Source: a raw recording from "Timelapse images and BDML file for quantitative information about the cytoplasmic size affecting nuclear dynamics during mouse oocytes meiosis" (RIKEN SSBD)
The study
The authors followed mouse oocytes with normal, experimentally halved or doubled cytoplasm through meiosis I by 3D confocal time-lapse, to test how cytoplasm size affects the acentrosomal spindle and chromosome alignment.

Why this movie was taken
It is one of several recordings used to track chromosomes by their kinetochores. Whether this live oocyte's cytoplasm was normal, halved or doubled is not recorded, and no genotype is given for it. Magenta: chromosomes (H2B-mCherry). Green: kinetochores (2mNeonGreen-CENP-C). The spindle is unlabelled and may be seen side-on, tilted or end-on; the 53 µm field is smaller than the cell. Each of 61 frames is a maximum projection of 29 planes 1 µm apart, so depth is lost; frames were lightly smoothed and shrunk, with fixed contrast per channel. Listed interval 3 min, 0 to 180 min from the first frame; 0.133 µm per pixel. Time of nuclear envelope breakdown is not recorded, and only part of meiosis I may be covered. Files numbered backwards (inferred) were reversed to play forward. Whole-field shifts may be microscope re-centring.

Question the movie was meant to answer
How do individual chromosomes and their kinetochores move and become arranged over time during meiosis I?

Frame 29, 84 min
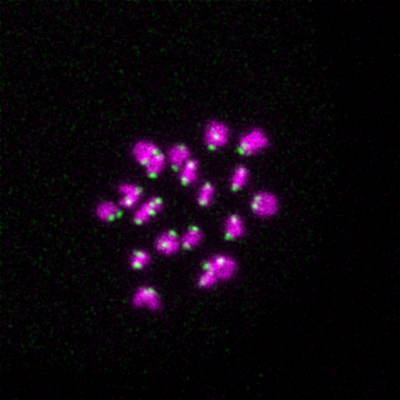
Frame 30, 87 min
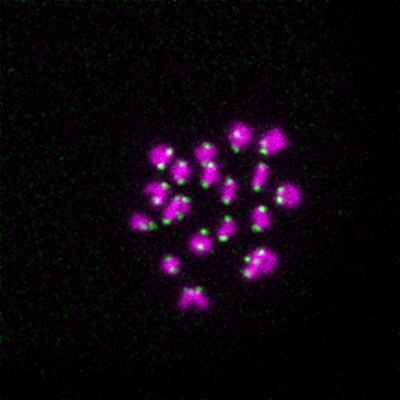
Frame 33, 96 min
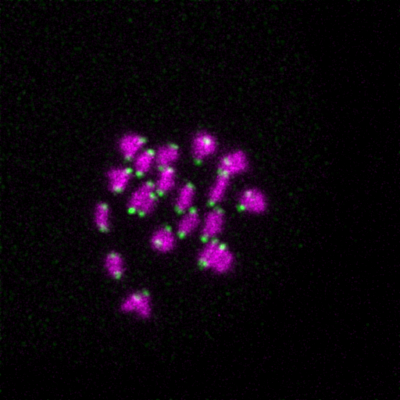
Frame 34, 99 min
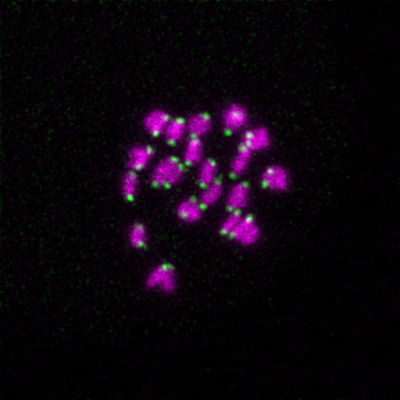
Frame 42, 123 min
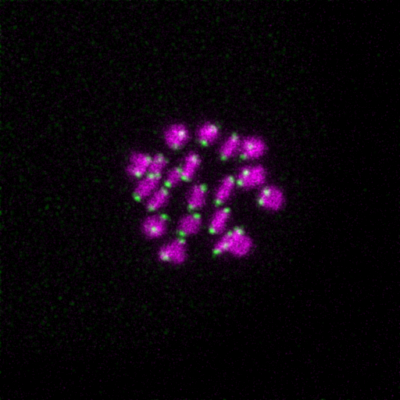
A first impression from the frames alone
The incoming outlier seems to dock on the outer kinetochore of an already stretched bivalent. Seen: from about 90 to 117 min the former outlier's closely spaced inward CENP-C signals abut or merge with the upper kinetochore of the slender right-hand bivalent. The two lie end to end, then part again by 123 min. During early docking (90-96 min) the slender bivalent's apparent span reaches about 4.3 µm. Established: in mitotic cells, unattached or mono-oriented chromosomes can glide along the kinetochore fibres of already bi-oriented ones, driven by CENP-E. Inference: the outlier may have come in along a mature neighbour's fibre, which would explain why its own kinetochores never part. If so, early bi-orientation of inner bivalents helps recruit rim bivalents. Caution: a mis-assigned kinetochore at the contact could inflate the 4.3 µm, and projection could fake the contact.

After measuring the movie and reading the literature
Late chromosome passes neighbour; docking not shown
In a live mouse egg cell, a stray chromosome pair rejoins the others and seems to touch the end of a stretched neighbour for about half an hour, but random placement round the group gives contacts as close about half the time in any one frame, untouched neighbours stretch just as much, and in both strays measured the attachment points lined up with the neighbour before coming that close.

The first reader saw a stray bivalent seem to dock on the outer kinetochore of a slender, stretched bivalent. They proposed that it had come along that neighbour's kinetochore fibre, which would explain why its own kinetochores never separate.

What cannot be tested comes first: these are maximum projections without labelled microtubules, so neither true contact nor a fibre can be seen, and projection alone could produce the docking.

The approach itself is there, as one event. The closest kinetochore distance falls from 3.8 µm at 78 min to 1.1 µm at 90 min and 0.8-0.9 µm at 96-99 min. Then the foci blur together, and by 120-123 min the outlier lies beside the neighbour, still 1.1-1.4 µm from its kinetochore. But the closeness is not special. Placing the outlier's pair at random angles round the group, at its own radius, gives a foreign kinetochore within 1.2 µm at 45-56% of angles in each of four frames, and in all four at 26%.

The stretch is not special either. The slender bivalent grows from about 2.4 to 3-4.5 µm, while 3 of 3 other slender bivalents measured grow to 3.9-4.6 µm over the same minutes. Spindle elongation or tilt would do this (inference).

The outlier's kinetochores do separate eventually: 0.7 µm at 78 min, 1.4-1.6 at 90-93 min, 2.0-2.9 µm from 129 to 162 min. Against my own first reading, the 1.4-1.6 µm at contact lies within earlier crosswise values (0.9-1.6 µm), so in this cell clear parting follows the contact. What precedes contact is turning: the pair goes from 89° to 8-10° from the neighbour's axis by 84-87 min.

In the companion oocyte L1, one of two outliers was measured. Its pair turns from 47-87° to 3-21°, reaching 2.4 µm separation, before it comes within 1.1 µm of a stretched bivalent's kinetochore. So turning precedes near-contact in 2 of 2 outliers measured; 80% of random positions in L1 are equally close. The other L1 outlier joined beside a blunt bivalent (by eye).

Sliding of distant chromosomes along spindle microtubules before bi-orientation is already described for mammalian oocytes, and gliding on a neighbour's fibre for PtK1 cells (PMC5372006). The likely source paper could not be opened. I conclude ordinary late congression, about 70%; that the turning marks bi-orientation is inferred. Fibre-guided recruitment is not excluded, at about 10%, and needs z-stacks and labelled microtubules.

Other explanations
1) Gliding of O along S's kinetochore fibre (the reader's idea), about 10%. For: O comes in roughly along S's axis (lateral offset at most 1.7 µm); clear parting follows contact; such sliding is established in mitotic cells. Against: no fibre or depth visible; contact at chance level; the fact it was to explain (kinetochores never parting) is false.
2) Pure projection overlap with O and S several µm apart in z, at least 40% as an account of the contact alone (it overlaps with the best explanation). For: 29 planes are collapsed; the rotation test gives 26% for all four frames. Against: the apparent contact lasts about 9 frames, and the rotation test covers only f31-34.
3) Docking pulls on or stretches S, under 5%. Against: 3 of 3 bivalents away from O lengthen equally.
4) Physical linkage between O and S, under 5%. No evidence; O later sits beside S.
5) O's turning and opening are only a change of viewing angle, about 25% for the main movie. For: separation was already up to 1.6 µm crosswise at f17. Against: separations of 2.0-2.9 µm at f43-f55 exceed any earlier value.

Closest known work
Nearest opened: PMC5372006 (passages opened), a review of congression. It says that in mammalian oocytes chromosomes far from the equator slide along spindle microtubules to the prometaphase belt before bi-orientation, shows the PtK1 example of a mono-oriented chromosome sliding with its leading kinetochore on a neighbour's k-fibre (Kapoor 2006), and notes CENP-E appears to be required in mammalian oocytes. Same: a distant chromosome joins the belt near other bivalents. Different: no microtubules here. Left as new: nothing established; only two projected examples of an outlier's pair turning axial while rejoining.
PMC12457643 (passages opened), Kif11 oocytes: inner-region bivalents stretch earlier than outer ones (citing Takenouchi 2024), with KIF11-driven spindle elongation allowing stretching. It fits stretched inner bivalents and a later rim outlier without docking.
PMC12540835 (abstract only): favours CENP-E starting congression by stabilising end-on attachments rather than gliding. PMC5832872 (abstract only): lateral attachments aid alignment and bi-orientation.
Kitajima 2011 (Cell) and Takenouchi 2024 were not opened.

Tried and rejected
Counting cross-chromosome spot pairs by watershed and tracking contact persistence: both miss the O-S contact once the two fuse (f33, and the long-contact list), so neither is a valid null; the rotation test replaces them. That test takes random angles at one radius and does not stop O from overlapping other chromosomes; at f29 it lists a foreign spot 1.1 µm from O where hand tracking gives 2.8 µm to U, possibly a noise spot or a stray part of O's signal. My first draft said O's kinetochores 'begin to part before contact' in the main movie: withdrawn, because 1.4-1.6 µm is within the earlier range; only the turning precedes contact. Assigning all foci in f35-f40: rejected as ambiguous. The 4.3 µm span as purely a mis-assigned kinetochore: possible at f31, but untouched bivalents reach 3.9-4.6 µm.

